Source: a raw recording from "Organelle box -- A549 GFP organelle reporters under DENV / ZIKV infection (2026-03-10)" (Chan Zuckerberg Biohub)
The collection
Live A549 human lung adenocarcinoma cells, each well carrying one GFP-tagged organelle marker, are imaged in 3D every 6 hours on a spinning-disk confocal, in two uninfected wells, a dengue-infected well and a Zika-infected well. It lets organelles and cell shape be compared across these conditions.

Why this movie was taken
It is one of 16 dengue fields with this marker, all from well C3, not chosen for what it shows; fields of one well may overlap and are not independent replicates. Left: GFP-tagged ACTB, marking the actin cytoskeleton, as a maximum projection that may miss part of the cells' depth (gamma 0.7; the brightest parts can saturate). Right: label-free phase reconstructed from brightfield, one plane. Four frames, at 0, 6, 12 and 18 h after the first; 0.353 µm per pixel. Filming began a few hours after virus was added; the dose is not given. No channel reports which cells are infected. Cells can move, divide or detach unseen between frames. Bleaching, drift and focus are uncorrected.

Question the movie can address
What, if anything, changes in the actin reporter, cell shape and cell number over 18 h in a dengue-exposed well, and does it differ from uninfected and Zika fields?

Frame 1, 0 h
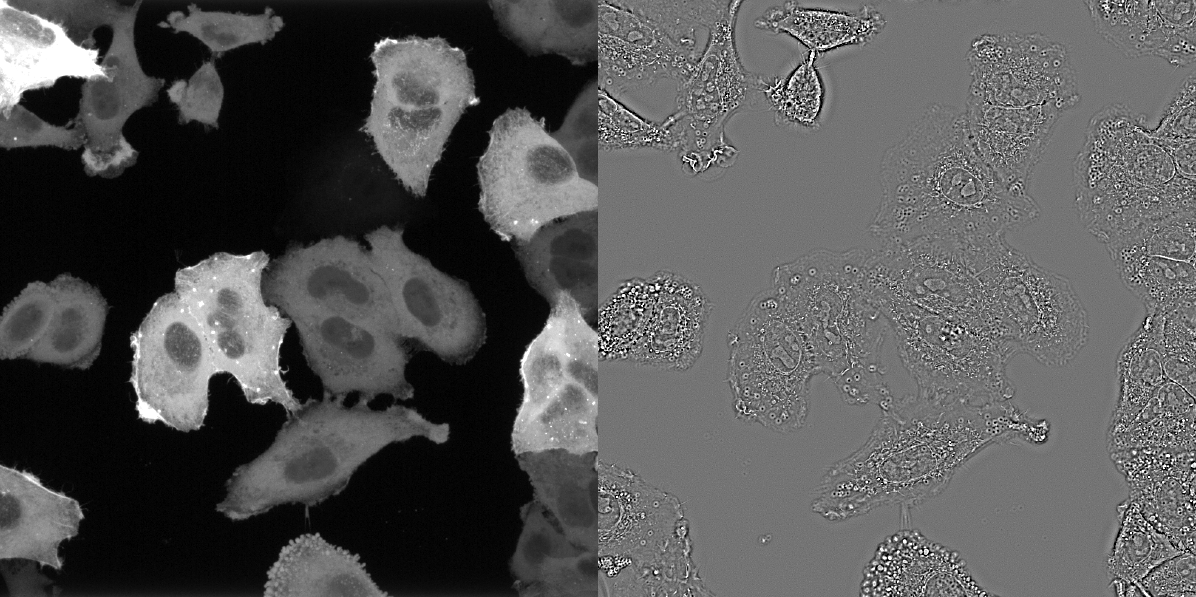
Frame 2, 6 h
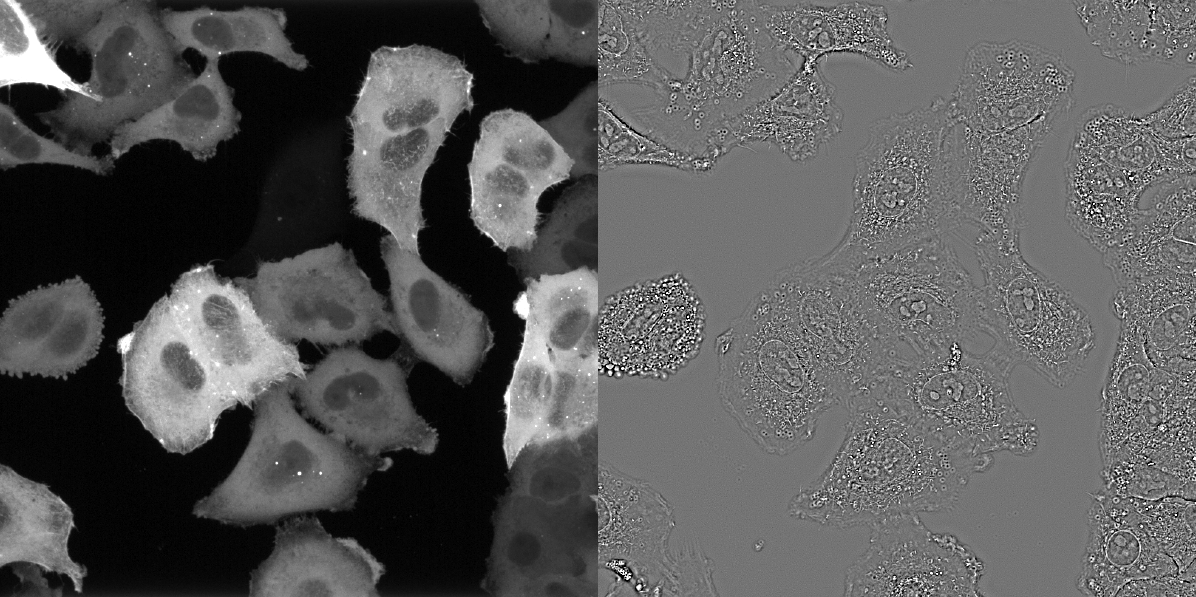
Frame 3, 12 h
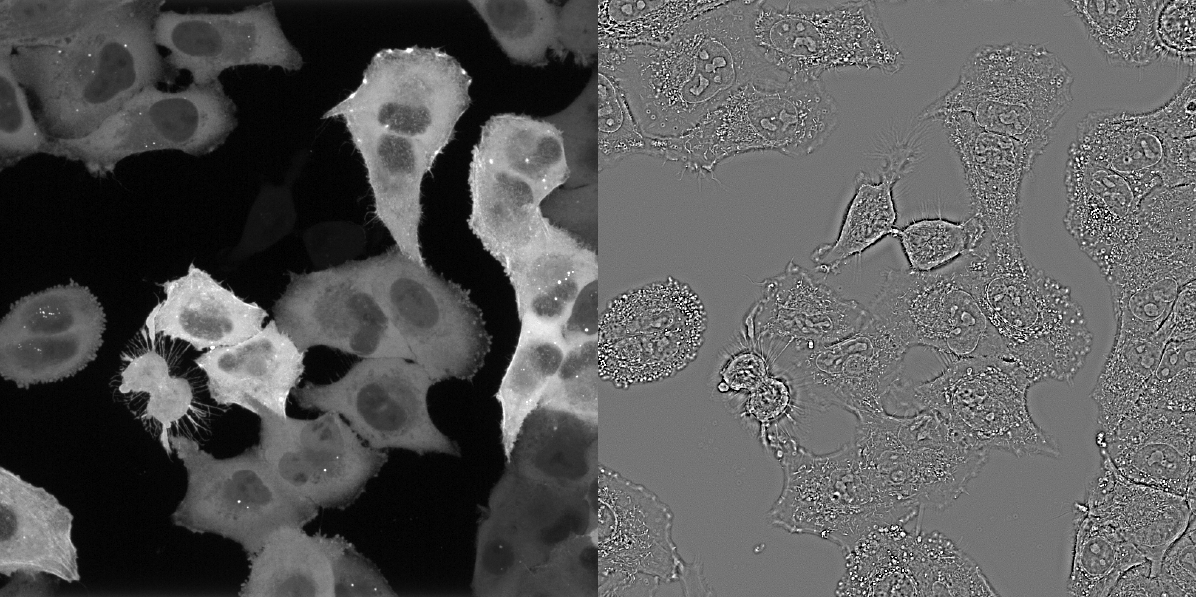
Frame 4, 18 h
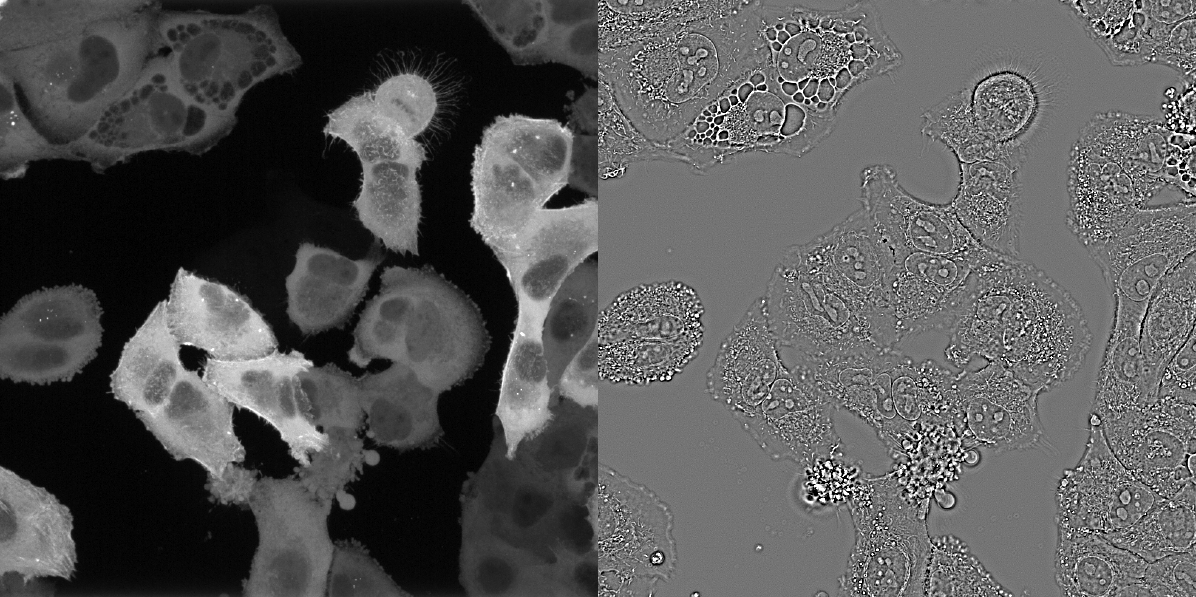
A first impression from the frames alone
Two forms of deterioration coexist: spread vacuolated cells and shrunken blebbing bodies. Seen: vacuolated cells remain flat and attached with continuous edges, whereas the blebbing bodies are compact, coarsely granular and bear large rounded blebs that still contain diffuse reporter. At the right margin a granular body lies beside vacuolated cells. Known: blebbing requires contractile cortex and is typical of apoptosis, while paraptosis-like death vacuolates without it. Inference: these are either two death routes or early and late stages of one. No cell is caught converting, and the blebbing cells showed no large vacuoles at 12 h.

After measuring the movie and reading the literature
Vacuole-filled and blebbing cells in one dengue field
In a dengue-exposed culture at 18 hours some cells are still flat but packed with vacuoles while others are shrunken blebbing clumps, and pictures taken 6 hours apart cannot tell whether these are two ways of dying or two stages of one.

First, what could not be tested. Whether these are two death routes or two stages needs frames every 5-10 min, caspase-3/7 and membrane-impermeant dyes, and an infection marker. None exists here, so the interpretation stays undecided and virus as the cause is unproven.

The observation holds. At 18 h the dengue field contains flat, attached cells packed with reporter-poor vacuoles and, below the island, two compact granular bodies with rounded blebs that still hold GFP-actin. They cover 298 and 461 µm2 where flat cells of 893 and 1057 µm2 lay at 12 h, and phase texture more than doubles. That the bodies are those cells is inferred from position.

Both forms occur at 18 h in 2 of 3 dengue fields, all from one well. Vacuolated cells are also in the one Zika field and in 0 of 2 uninfected fields. Compact or blebbing bodies are in 3 of 3 dengue fields, the Zika field, and 1 of 2 uninfected fields, where a bleb-covered nucleated cell lasts all 18 h. Blebbing alone therefore does not mean virus-induced death. Automatic vacuole counters failed: one missed the pair and another scored an uninfected field highest.

For separate routes: at 4 of 4 bodies with a whole cell in view 6 h earlier, that cell was flat without large vacuoles. Against: the pair became fully vacuolated within one interval, so such a stage could be missed; the place of the right-edge body already had a vacuole-like spot at 12 h; and one Zika cell has a large bleb at 12 h and vacuole-like compartments at 18 h. I give parallel routes 40%, stages 35%, unrelated background or debris 20%.

As a lead, the nucleus-to-cytosol reporter ratio rose in 4 of 4 vacuolated cells measured and fell in the single neighbour; by point measurement the neighbour rose slightly too. No uninfected cell was measured.

Could the imaging make this? The projection would not create rims seen in the separate phase plane, so the two forms are not a projection effect. It can produce the ratio change, because cytosol thinned around vacuoles dims the ring. It may also hide material outside its depth, so reporter totals are unreliable. The 6 h sampling is what makes conversion invisible.

The nearest opened paper describes vacuoles, apoptosis and necrosis together in Zika-infected neural progenitors; Zika-infected A549 that shrink and bleb are also known, as is apoptosis in dengue-infected A549. What is left is the side-by-side sight in live dengue-exposed A549: a new case of a known kind. The record reports nothing on it.

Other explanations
(1) Stages of one process, about 35%. For: small isolated Zika cell is knobbly at 6 h, has a large bleb at 12 h and vacuole-like compartments at 18 h, though there the bleb comes first; right-edge body touches a vacuolated patch and had a vacuole-like spot at its place at 12 h. Against: 0 vacuolated cells seen collapsing; but vacuoles appear mainly in the last frame, so collapse could not have been seen. (2) Bodies are background death, non-lethal blebbing or debris that drifted in, unrelated to virus, about 20%. For: uninfected1_8 has a bleb-covered nucleated cell for all 18 h and a second knobbly cell at 0 h near cells that later look flat; one DENV_9 granular patch has no clear body in GFP. Against: the control cell is present from the start and keeps its size; the dengue bodies are new at 12-18 h. (3) Other, including artefact, about 5%. (4) Vacuole origin (swollen ER, macropinosomes, endolysosomes) is untestable and independent of these.

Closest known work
Nearest opened: PMC9555206 (passages): Zika-infected human neural progenitors show vacuoles/paraptosis-like death and also apoptosis and necrosis; same pairing of modes, other virus and cells. PMC7697661 (passages): Zika in neural progenitors, vacuoles by electron microscopy plus caspase 3/7, 8, 9 activation; authors say various death mechanisms occur. PMC7349056 (passages): Zika-infected A549, shrinkage and membrane blebbing with caspase-3/7 rise at day 4; same cell line, no passage on vacuoles returned. PMC7508361 (passages): Zika in myoblasts, caspase-independent paraptosis-like vacuolation. PMC3817122 (passages): dengue in A549, cell death with apoptosis by TUNEL, stronger with IFIT3 knockdown; no morphology comparison in the passages read. PMC8121593 (passages): dengue coculture vacuolates monocytes (82.5% vs 24.1%). Monel et al. 2017, PMC5470047: tried, not in the open collection; known only through citations in checks: ER-derived vacuolation and paraptosis-like death in Zika-infected HeLa, fibroblasts and astrocytes. Left as new: both forms side by side in live dengue-exposed A549, at 6 h steps, with an actin reporter. My search covered open papers' titles and abstracts only.

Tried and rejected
Dark-blob counter picked cell edges and gave 106 in an uninfected field at 18 h against 86, 81, 93 in dengue: against my reading, but non-specific. A narrow-hole counter missed the obvious pair (11 at 12 h, 10 at 18 h): failed its positive control. Combined with phase texture it gave 25, 28, 12 for DENV, 14 for ZIKV and 8, 5 for uninfected at 18 h; but uninfected2_12 reached 13 at 12 h, above DENV_9 at 18 h, and DENV_13, where I see no clear vacuolated cell, scored highest. Not used. Phase-texture patches find the bodies but also ordinary thick cells and the uninfected blebbing cell. Total reporter of the pair (2693 summed at 12 h, 2250 at 18 h) is not interpretable because the 18 h outline includes a neighbour. No blinded scoring and no uninfected nucleus/cytosol ratios were done; no tool calls were left.

